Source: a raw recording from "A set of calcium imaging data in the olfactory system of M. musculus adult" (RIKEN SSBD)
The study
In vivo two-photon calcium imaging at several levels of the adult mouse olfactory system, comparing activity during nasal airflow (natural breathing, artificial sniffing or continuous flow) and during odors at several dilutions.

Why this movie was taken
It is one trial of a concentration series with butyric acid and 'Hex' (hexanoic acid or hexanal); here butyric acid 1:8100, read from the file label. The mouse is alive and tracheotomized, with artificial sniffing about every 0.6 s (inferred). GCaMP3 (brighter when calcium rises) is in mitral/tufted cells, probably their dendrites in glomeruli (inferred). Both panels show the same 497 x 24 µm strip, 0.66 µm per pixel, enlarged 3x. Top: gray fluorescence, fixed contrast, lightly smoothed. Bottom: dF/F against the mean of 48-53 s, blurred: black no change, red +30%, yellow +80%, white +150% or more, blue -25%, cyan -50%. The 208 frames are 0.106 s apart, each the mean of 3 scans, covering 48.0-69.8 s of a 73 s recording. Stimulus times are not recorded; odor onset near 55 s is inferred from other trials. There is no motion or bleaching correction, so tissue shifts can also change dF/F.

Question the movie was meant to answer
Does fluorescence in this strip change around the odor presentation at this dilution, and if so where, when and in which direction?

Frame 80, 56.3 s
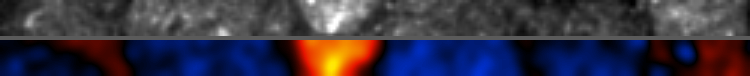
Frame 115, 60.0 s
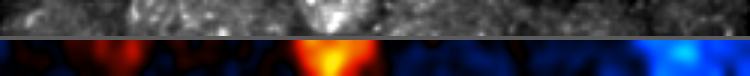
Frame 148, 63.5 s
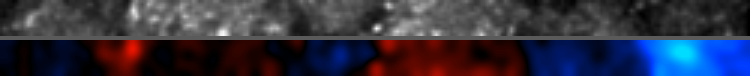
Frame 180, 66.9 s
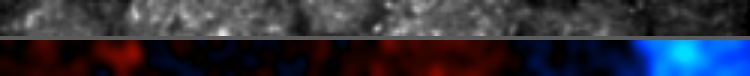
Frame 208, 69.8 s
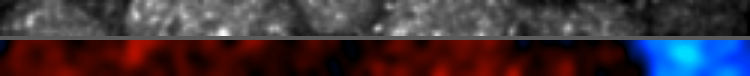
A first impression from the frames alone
Brief odor excitation turns into silencing that outlasts the odor, in the most strongly sniff-driven glomerulus. Seen: the tufts jump at about 55.1 s, peak near +47% at 55.4 s, pass through baseline at about 56.4 s, and stay 30-36% down with no sniff pulse to 69.8 s. This level is well below the pre-odor troughs of about -12%, and neighbouring glomeruli still pulse. The decline itself is smooth, without sniff modulation, while the small domain pulses at every sniff. Established: GCaMP3 can fall well below baseline only where resting calcium was high enough to be reported, so this glomerulus probably had tonic activity. Inference: a very sensitive receptor population may enter depolarization block or deep adaptation, or lasting presynaptic or local inhibition may hold the tufts silent. A dilute odor leaving a long after-effect that also removes airflow input would matter for coding across successive sniffs.

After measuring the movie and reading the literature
Butyric acid silences one glomerulus beyond the odor
In one glomerulus of one mouse, butyric acid caused a burst lasting about two sniffs and then an almost complete loss of the usual calcium pulse at each sniff, lasting to the end of the clip, 7.7-8.0 s after a neighbour's odor response had ended, in 3 of 3 butyric acid trials and 0 of 2 'Hex' trials.

What cannot be tested comes first: there is no axon, glutamate, spike or blank-air recording, and odor timing is not recorded. The event is seen; its cause is inferred.

Before butyric acid 1:8100, the glomerulus at the right end has the strongest sniff response of six areas, 21.5% of resting fluorescence against 6-13%. At 55.06 s, one frame before the small responding domain, it rises, peaks at 55.37 s, crosses baseline at 56.43 s and settles well below it: -31% then -36.5% in the dF/F panel, against pre-odor troughs of -15%. The sniff pulse is then 0.30% of F0, within noise, while neighbouring areas keep pulsing. The small domain is back near baseline by 61.90 s, so the silence outlasts it by 7.9 s and has not ended at the clip's end.

The sequence appears in 3 of 3 butyric acid trials and 0 of 2 Hex trials, all in one mouse. A focus or bleaching cause is unlikely: neighbouring texture stays registered (r 0.96-0.99 in this movie), and all five trials start with normal pulses. Averaging three scans still resolves sniffs elsewhere, so processing could not remove the pulse only here; z-motion was not measured directly.

Some results cut against a clean story. In the 1:300 trial a remnant of about 2% of the pulse may persist. The same glomerulus dips to about -40% after Hex while still pulsing, so a milder after-effect is not special to butyric acid. The small domain is as dose-flat as this one, so the labelled 27-fold dilution may overstate the range. And low calcium does not prove tonic firing: with decay times of 0.40-0.45 s, sniff-driven input alone explains the pedestal, but at 0.35 s a small steady part remains.

I favour loss of sensory input (about 55%): very sensitive receptor neurons driven into silence and held there, perhaps by residual odor. Odor and airflow signals share those neurons, so both would vanish. Strong odor leaves sensory neurons only a few onset spikes (PMC8369031). Burst then silence, also to mechanical puffs, was shown in OMP knockouts, not heterozygotes (PMC7198493). Lasting inhibition of this glomerulus is the main rival (about 28%). M/T depolarization block fits less well because calcium falls.

The nearest paper opened, PMC8059884, ties M/T suppression to reduced glutamate. What remains is the lasting loss of the airflow pulse after a brief burst, not found in what I could open; the source paper was unavailable and may plot it.

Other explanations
1. Lasting presynaptic or local inhibition of this glomerulus (about 28%). For: neighbours lose part of their pulse during butyric acid (g3 13.2 to 6.4% of F0), and this glomerulus dips after Hex. Against: it would have to be near complete here for 7.7-8.0 s after the neighbour's response while other areas recover or rebound. Not excluded.

2. Intrinsic M/T shutdown: depolarization block or long afterhyperpolarisation (about 10%). For: follows the strongest burst. Against: block should keep calcium high; an afterhyperpolarisation this long and flat would be unusual (slope -0.10, +0.06 and -1.05 %/s). Not excluded.

3. Focus shift, movement, bleaching or photodamage (about 3%). Against: neighbours stay registered, same time course in 3 of 3 butyric acid trials, 0 of 2 Hex, and all five trials start with F0 0.21-0.29 and sniff pulse 20.7-23.1% of F0.

4. Indicator, display or averaging effect (about 2%). Black level sets the percentages but cannot remove a pulse here only.

5. Odorant acting as receptor blocker after brief activation, or a delivery peculiarity (about 2%). No test here.

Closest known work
Nearest opened: PMC8059884, glutamate and M/T calcium imaging. Suppressive M/T responses nearly always accompany reduced glutamate; adaptation grows with concentration. Left as new, as far as I could read: a burst followed by loss of the airflow pulse for seconds after odor.

PMC8369031 (opened): review; sensory firing shrinks to a few onset spikes at strong odor, recovery within seconds; cites Lecoq 2009 as the terminal-imaging exception. No M/T floor or lost sniff response in passages read.

PMC7198493 (opened): OMP-knockout sensory neurons burst then fall silent, including to mechanical puffs (4.7 s suppression). Same: burst, silence, lost mechanical response. Differs: knockout; heterozygous cells not silenced.

PMC8474650 (opened): M/T output declines over repeated odor with stable input; some output glomeruli change polarity or are suppressed. Favours a bulb site.

PMC4585128 (opened): habituation after 30 s odor, recovery by 6 min, attributed to the periphery. Reduced response, not silence.

PMC11908152 (opened): non-monotonic M/T glomeruli linked to sensitivity; says the decrease is not rapid adaptation.

PMC9352350 (opened): acid-sensitive glomeruli, sensory input only.

PMC5719977 (opened): mitral adaptation to background odor; no match in passages read.

Lecoq 2009 (PMC6666444): not open, seen only as cited.

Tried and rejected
Drift, z-shift, bleaching, photodamage, repeated frames, black clipping: rejected. Residual sniff pulse: the measure finds 18-20% in Hex trials; in butyric acid 2 of 3 trials are at noise, and Bua300 is borderline.

Tonic firing, rechecked: my first version leaned on tau 0.45 s. Pre-odor falling phases give median 0.45-0.49 s but fastest 0.35-0.37 s. At 0.40-0.45 s inferred input falls to about zero between sniffs; at 0.35 s, 0.29-0.45 remains against a mean of 2.66-2.96; at 0.25 s much more (1.27-1.43 of 3.75-4.13). So sniff drive explains most of the pedestal, and a tonic part is neither needed nor excluded.

Dose effect on burst or floor: none clear in three trials. Recovery within the clip: none; seen only as normal baselines in other trials, order inferred from file numbers. Last 3 s of the recording are not in the movie.

Processing: 3-scan averages (0.106 s) still resolve 0.6 s sniffs in neighbours and in Hex; the 4 um blur affects dF/F only; the strip excerpt cannot show the rest of the glomerulus, and z-motion cannot be measured directly.

